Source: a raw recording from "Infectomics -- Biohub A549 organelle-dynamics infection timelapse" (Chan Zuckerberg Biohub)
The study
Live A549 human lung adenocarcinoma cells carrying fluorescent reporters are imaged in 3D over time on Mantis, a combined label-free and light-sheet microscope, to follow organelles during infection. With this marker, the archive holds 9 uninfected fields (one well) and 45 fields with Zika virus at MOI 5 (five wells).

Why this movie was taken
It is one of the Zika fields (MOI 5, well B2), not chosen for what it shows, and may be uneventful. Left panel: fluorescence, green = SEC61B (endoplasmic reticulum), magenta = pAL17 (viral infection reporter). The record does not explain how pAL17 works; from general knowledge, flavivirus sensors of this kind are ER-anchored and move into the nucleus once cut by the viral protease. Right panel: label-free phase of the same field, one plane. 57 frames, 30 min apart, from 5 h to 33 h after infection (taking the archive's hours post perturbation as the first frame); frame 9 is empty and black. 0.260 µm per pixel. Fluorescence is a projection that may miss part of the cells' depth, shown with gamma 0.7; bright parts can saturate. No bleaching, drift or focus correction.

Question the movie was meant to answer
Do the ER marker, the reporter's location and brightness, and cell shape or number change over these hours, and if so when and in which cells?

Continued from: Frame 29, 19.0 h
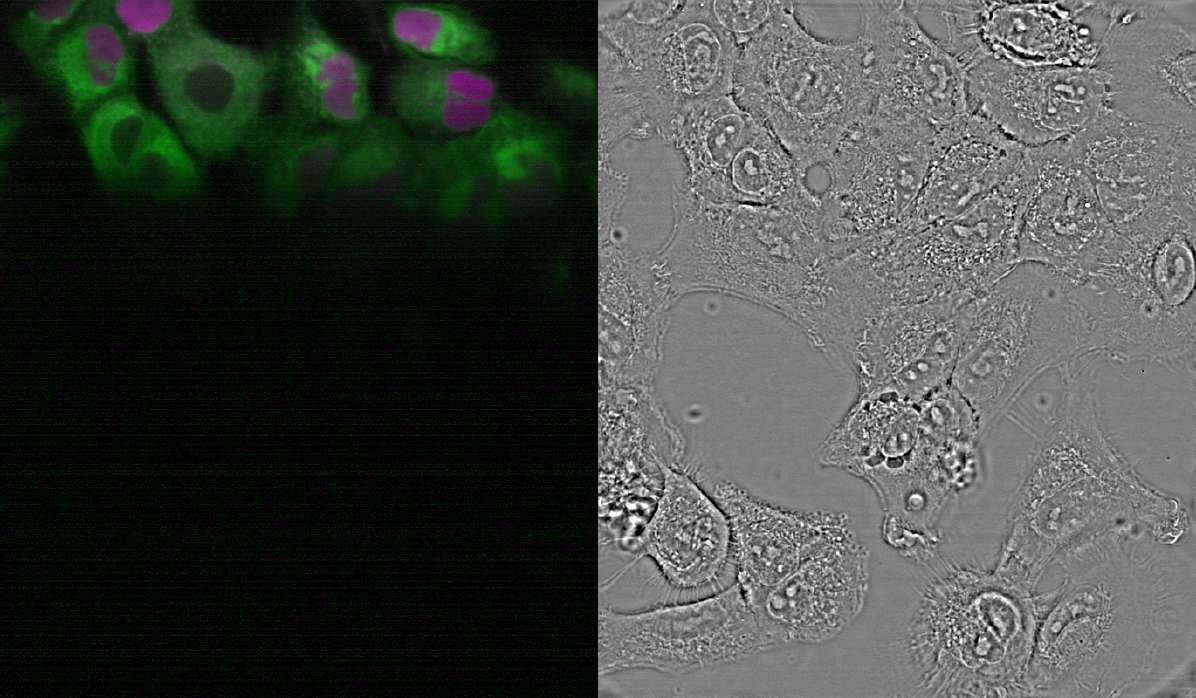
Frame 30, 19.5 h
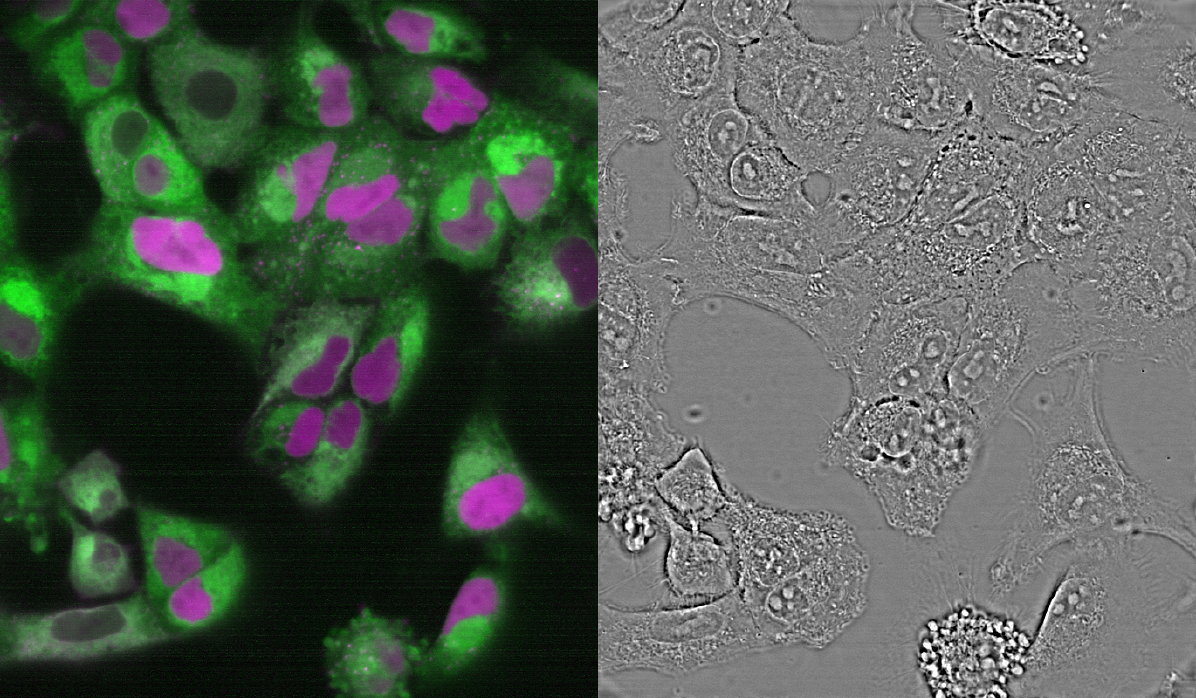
The paired-nucleus cell at the bottom, which drew in its margin at 19.0 h, has probably started to die. It is now a rounded mass covered in blebs, with SEC61B broken into surface knobs and pAL17 only dim in a small nuclear remnant. Contraction followed by dense blebbing fits apoptosis. At 18.5 h its SEC61B was still spread and its two nuclei held nearly twice the cytoplasmic pAL17, so reporter entry, but no compact ER mass, came first. Its neighbour stays spread, with strong nuclear pAL17 against a compact SEC61B mass, so that infection-like pattern need not mean immediate death.

The other contracting cell has probably divided: two small, linked cells now occupy its place, with low nuclear pAL17 and reporter still in the cytoplasm. The nuclear outline at 19.0 h was therefore weak evidence against mitotic entry. Its nucleus had held over twice the cytoplasmic pAL17 at 18.5 h, so reporter entry does not bar a cell from division.

With both markers readable again, crescent and indented nuclei still border ER masses, and both once-low daughters now hold about twice as much pAL17 in the nucleus as in the cytoplasm, confirming late entry. The cell beside the debris flattens its ruffled tip, while round bodies remain near its nucleus without bright marker-filled fragments, leaving uptake unproven.

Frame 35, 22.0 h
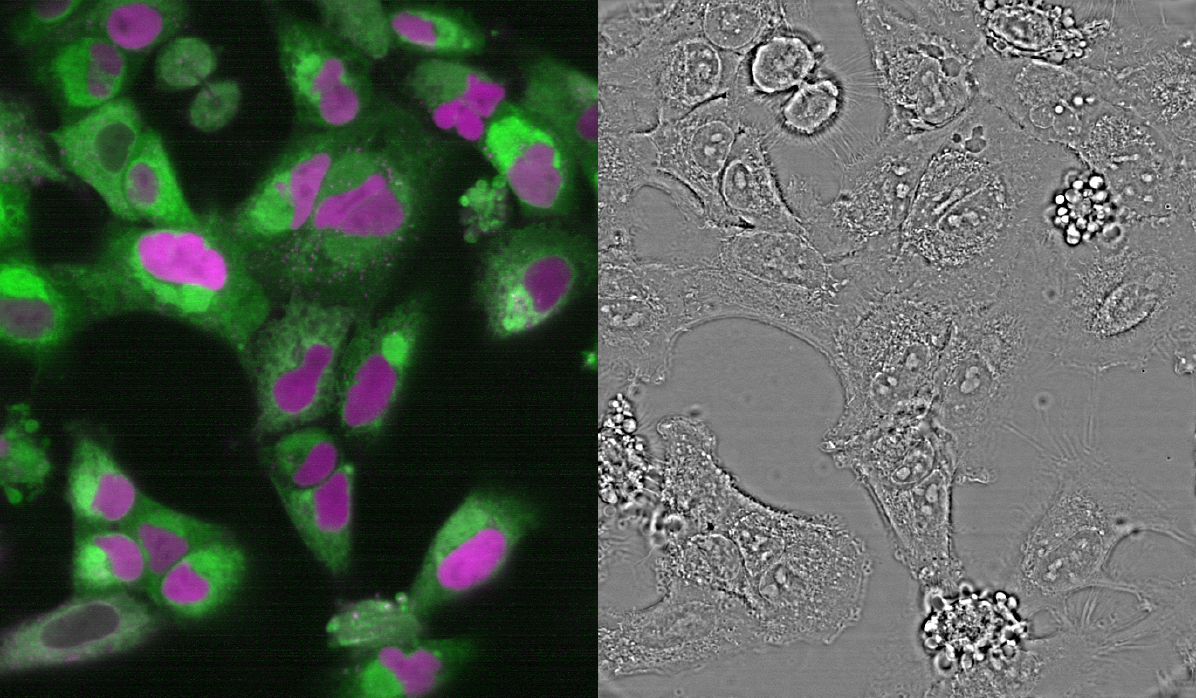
The cell that carried the earliest ER mass now dies, the first clear case of death following a juxtanuclear ER mass. The SEC61B-rich cell keeps its crescent nucleus around the mass, but its nuclear pAL17 falls by nearly half between 19.5 and 20.0 h and fades further by 21.0 h while SEC61B stays bright. It still looks intact at 21.5 h and is a cluster of bleb-like bodies at 22.0 h, probably through apoptosis. Losing reporter from an intact-looking nucleus two hours beforehand suggests an early failure of nuclear retention. The SEC61B-rich edge cell, now lying against it, survives with its own mass. A left-edge cell also collapses into blebs by 22.0 h, and the blebbed bottom cell never recovers.

Other suspected infections persist: the spindle-shaped, elongated cell beneath compacts its ER streak into a dense ball at its nuclear tip while its nuclear pAL17 rises only modestly. The once-low daughters keep gaining and now hold over three times as much pAL17 in the nucleus as in the cytoplasm, with SEC61B still spread, so ER remodelling and reporter entry are not tightly coupled.

A cell with little nuclear pAL17 still divides: the large dark-nucleus cell blurs its nuclear outline at 21.5 h and forms two bridged, rounded daughters by 22.0 h. The daughters seen at 19.5 h refill their nuclei with pAL17 by 20.0 h and spread, confirming that division; the timing favours re-import over new cleavage.

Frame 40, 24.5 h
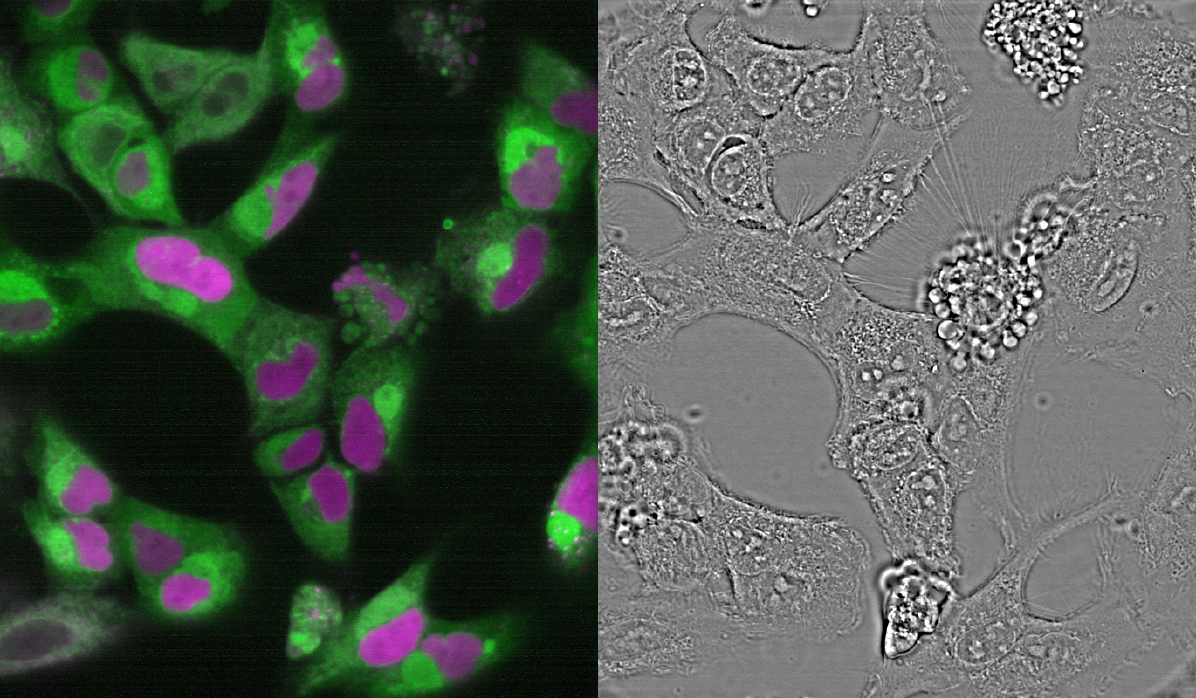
Cell death is now accelerating among cells with nuclear pAL17. The lobed-nucleus cell at upper right becomes a blebbing mass at 23.0 h, its neighbour at the top contracts and then fragments by 23.5 h, and another top-edge cell follows at 24.0 h. By 24.5 h the large central mass has collapsed into blebs around a shrunken pAL17-positive remnant. What looked like one creased nucleus there was two, each with its own nucleolus: they lay apart until about 18.5 h, then pressed together, and their unequal pAL17 levels drew closer. Fusion of two neighbours, or one cell lying over the other, could explain that, and both nuclei were lost in the same collapse. Each final collapse fits apoptosis. Infection is a likely driver, but the central mass had no compact ER ball, so a visible mass is not a necessary step before death.

The cells from the 22.0 h division spread instead, and their nuclei hold about as much pAL17 as the cytoplasm, again showing that division alone does not load it.

In survivors, ER reorganisation continues: the elongated cell's SEC61B ball becomes ring-like with a dimmer centre, perhaps membranes packed around an SEC61B-poor core. A right-hand cell, low in pAL17 at 18.5 h but now clearly positive, gathers patchy ER into one rounded mass as its nucleus curves around it, supporting infection-linked remodelling.

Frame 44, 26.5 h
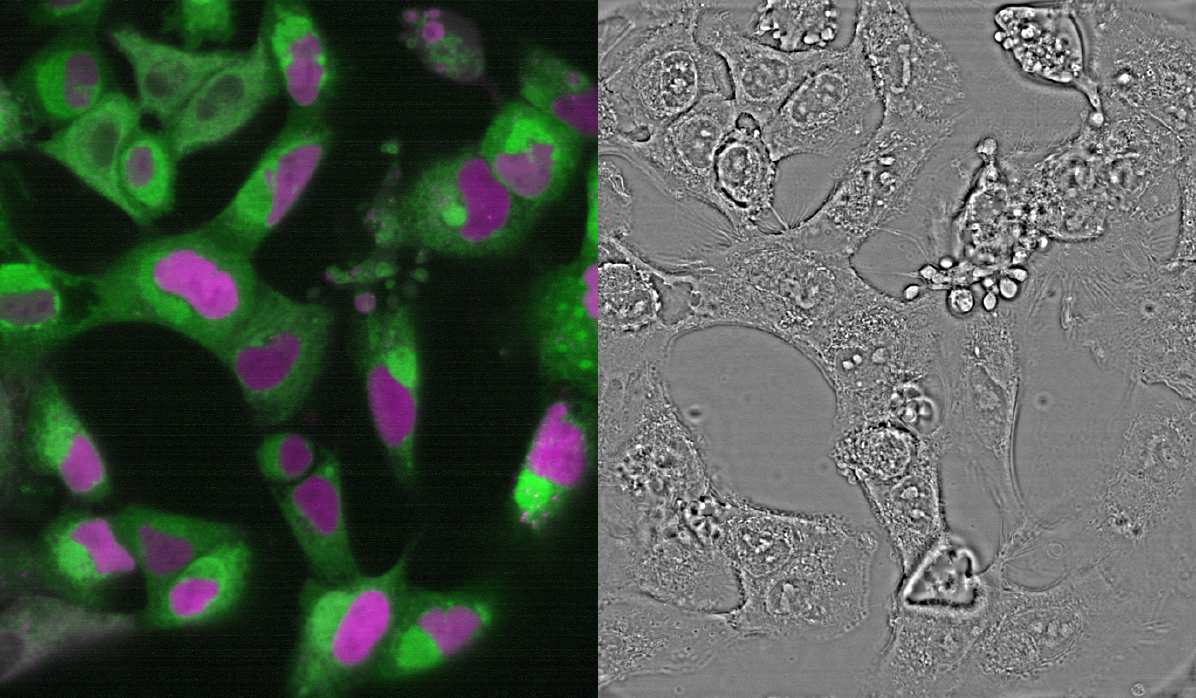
The cells now pass through a lull: no intact cell in full view collapses, while earlier corpses disintegrate and survivors keep reshaping their ER. The central cell loses its shrunken pAL17-positive nucleus by 25.0 h, then scatters into bodies carrying SEC61B and pAL17 in different proportions, as apoptotic fragmentation would. The bottom corpse loses both markers by about 26.0 h and becomes a smoother, angular body in phase; membrane rupture and leakage are likely, though it could have left the imaged depth.

Among suspected infections, the elongated cell's SEC61B ring fills into a wedge against its nucleus as the cell narrows, so the ring was transient or depended on viewing angle. The right-hand cell's ER mass shrinks within an increasingly indented nucleus, while nuclear pAL17 changes little. ER packing therefore continues without new reporter entry.

The low-pAL17 cells above keep dark nuclei and spread ER, so responses remain uneven. A neighbour and a left-edge cell round up with pAL17-containing nuclei intact, so neither can yet be called dying.

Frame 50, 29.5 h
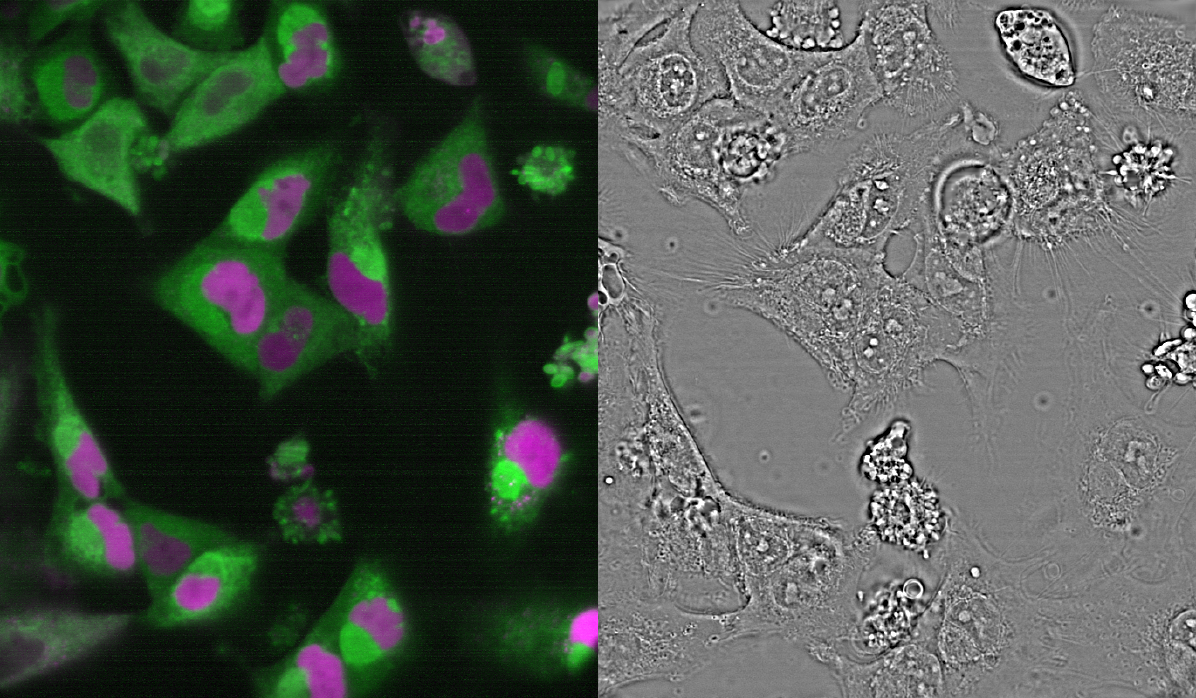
Death resumes among cells with nuclear pAL17, by several routes. Two adjoining cells with diffuse SEC61B draw together at 27.5 h and both bleb by 28.0 h around shrunken pAL17-positive remnants, supporting apoptosis without a preceding ER mass. In contrast, the upper cell of the right-hand pair, with a bent nucleus beside dense ER, fragments by 29.0 h, and a right-edge cell with clumped ER follows by 29.5 h. The rounded neighbour of the low-pAL17 cells flattens somewhat by 28.0 h, then blebs between 29.0 and 29.5 h, so its rounding was not yet a commitment to death.

Among survivors, the brightest right-hand cell pushes out a nuclear lobe around 28.0 h and draws it back, keeping its compact ER ball; its indented neighbour's ER mass loosens while nuclear pAL17 persists. ER packing therefore still varies independently of reporter entry. The blebbed central corpse becomes a smooth, marker-poor sphere, probably swelling in secondary necrosis. The nearby low-pAL17 cells remain spread.

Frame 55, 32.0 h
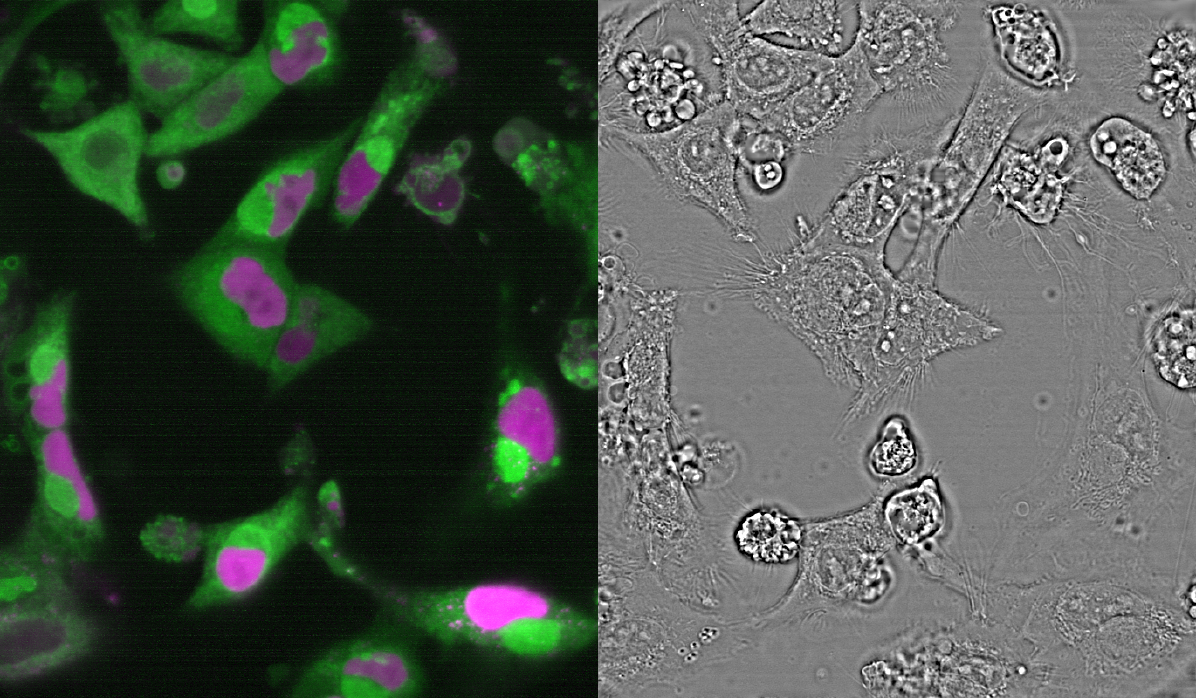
Death keeps striking, now in cells with quite different ER. In the lower-left group, the cell with the dimmest nuclear signal and spread SEC61B blebs by 30.0 h while its brighter neighbours survive. The bent-nucleus cell at upper right, whose rounded ER mass had loosened, migrates against the elongated cell by 30.5 h, then collapses by 31.0 h around a shrunken pAL17-positive remnant. An upper-left cell, dim in pAL17 but with a nucleus hollowed by adjacent SEC61B, looks intact at 31.0 h and is blebs at 31.5 h. This speed fits apoptosis. Neither brightness nor an ER mass predicts its timing, yet each of these nuclei held at least twice the cytoplasmic pAL17 beforehand, so even the dim ones had probably met the protease.

The most infection-like cells persist. The brightest right-hand cell keeps its ER ball and builds smaller SEC61B patches along its nucleus. Another, with very strong nuclear pAL17 and dense ER, migrates in from the edge; by 32.0 h a thin process reaches from it toward a corpse, so it remains motile. Two right-hand corpses become smoother and vacuolated, probably in secondary necrosis. The low-pAL17 group stays spread, though the sisters from the 22.0 h division are starting to hold more pAL17 in the nucleus than in the cytoplasm.

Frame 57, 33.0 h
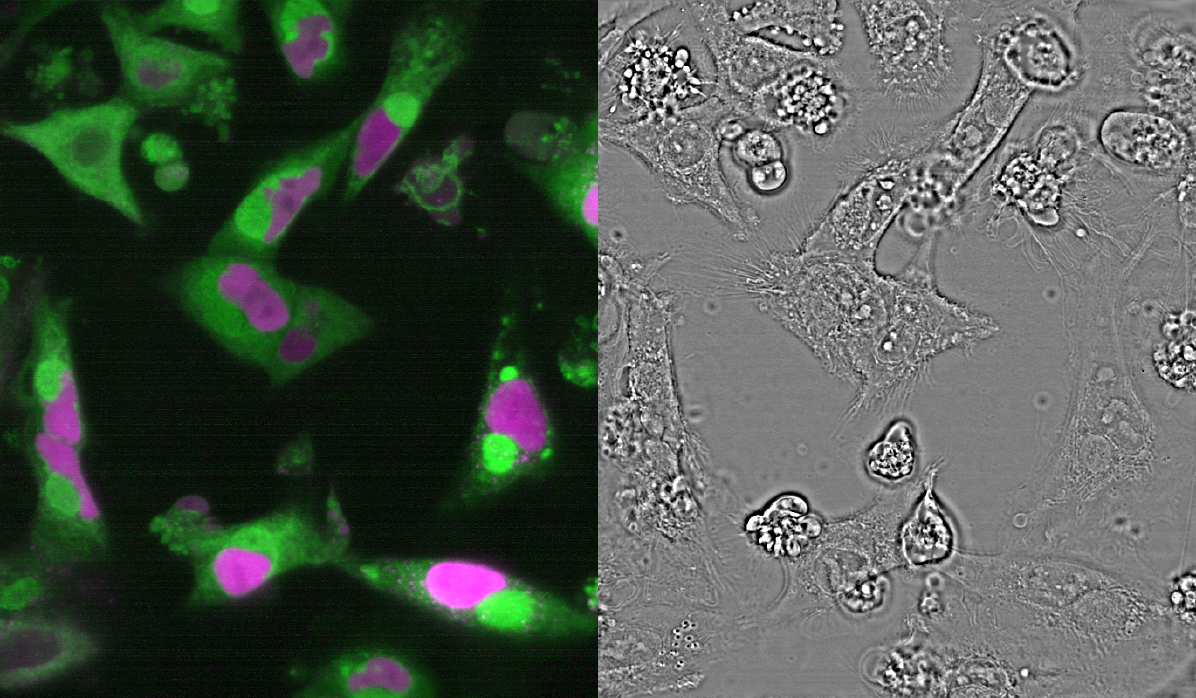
Death now reaches the upper-left, low-pAL17 group. An elongated cell there, one of the sisters from the 22.0 h division, is intact at 32.5 h with spread SEC61B and a cluster of blebs at 33.0 h. This abrupt collapse fits apoptosis, again without an ER mass. Its pAL17 was dim, but the nuclear level had risen from below the cytoplasm at 22.5 h to about twice it at 32.5 h, so late infection is the likeliest cause, with signals from dying neighbours a possible addition. Its triangular neighbour, whose nucleus still only matches its cytoplasm, stays spread.

The strongest suspected infections survive. The migrating cell draws its body along its leading process, which shortens, carrying its pAL17-filled nucleus and ER mass together, so motility and polarity persist. In the brightest right-hand cell, the SEC61B lumps beyond the nucleus merge into one rounded body while the main ball stays compact; Zika ER clusters merge in this way in other cells (PMC10754076). A lower-left corpse swells larger blebs, one rich in pAL17, probably as secondary necrosis begins.

Over 28 h, nuclear pAL17 rises from about 10 h and death accumulates from 15 h, unevenly between cells. Uninfected fields of the same experiment stay flat for the reporter and grow denser instead, which makes infection the probable cause although no viral product is stained.

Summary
SEC61B marks the ER, where Zika virus should translate and cut its polyprotein; pAL17 probably enters nuclei when the viral protease cuts it. At 5 h most A549 cells were spread, and their nuclei held about 0.7 of the cytoplasmic pAL17, as in uninfected fields of the same experiment. From about 10 h some nuclei exceeded their cytoplasm; most did by 20–24 h, including two daughters that stayed low until about 17.5 h. Cells migrated and divided until at least 22 h, some with the reporter already nuclear. One ER mass present at 5 h became compact and indented its nucleus by 12.5 h, and similar masses became common by 17.5–24.5 h. That first cell lost its nuclear reporter from 20 h and died at 22 h. Death, probably apoptotic, was first seen at 15 h and became frequent from 22 h, with a lull near 26 h. Some corpses later swelled and smoothed, as in secondary necrosis. At 33 h several cells with strong nuclear pAL17 and dense ER masses survived beside a low-pAL17 cell with spread ER.

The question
Largely answered for this field. The reporter's location changes most clearly: no measured nucleus exceeded its cytoplasm by 7.5 h, about one in seven exceeded it 1.5-fold at 9.5–12.5 h, about half at 17–18.5 h and three quarters at 19.5–23.5 h. In three uninfected fields (one well) the ratio never passed 1.14 in 28 h. Overall pAL17 brightness falls, but it falls without virus too, so it says nothing about infection. SEC61B gathers into compact, nucleus-indenting masses in some cells at 12.5 h and many by 24.5 h; a bright juxtanuclear ER alone also occurs in uninfected cells. Blebbing deaths shrink the cell-covered area from about 0.67 of the field at 20 h to 0.52 at 33 h, while uninfected fields grow to 0.78–0.95. Two cells whose nuclei never clearly exceeded their cytoplasm survive to 33 h. The 19.0 h fluorescence is mostly missing. Without viral staining, infection of each cell remains probable, not proven.

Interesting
First, ER masses and death are poorly coupled, whereas reporter entry and death go together: cells die with diffuse ER or with dense masses, but every dying cell that could be measured beforehand held at least about 1.8 times as much pAL17 in its nucleus as in its cytoplasm, even when dim. Many such cells also survive to 33 h, so entry does not set the time of death. In A549 cells RIG-I signalling protects against Zika-induced apoptosis (PMC7349056), so uneven interferon responses might explain the spread. I am confident of the pattern, less of the cause; caspase imaging with an interferon reporter, then NS3 staining of tracked cells, would test it.

Second, nuclei bend around ER masses, which pass through ring, wedge and ball forms (24.5–26.5 h) and merge. Zika gathers ER into perinuclear replication compartments, rising from about 16 h, in other work (PMC10754076). The mass may press on the nucleus, but low-pAL17 nuclei were also deformed by 15 h, and lobed nuclei occur without virus. Confidence is moderate; correlative electron microscopy would help.

Third, the many pAL17 puncta at 5 h are almost gone by 20 h, but an uninfected field loses them at the same rate, so this is not a viral effect. Reporter turnover, lysosomal clearance or bleaching could each explain it; a lysosome dye and a field imaged less often would separate them.

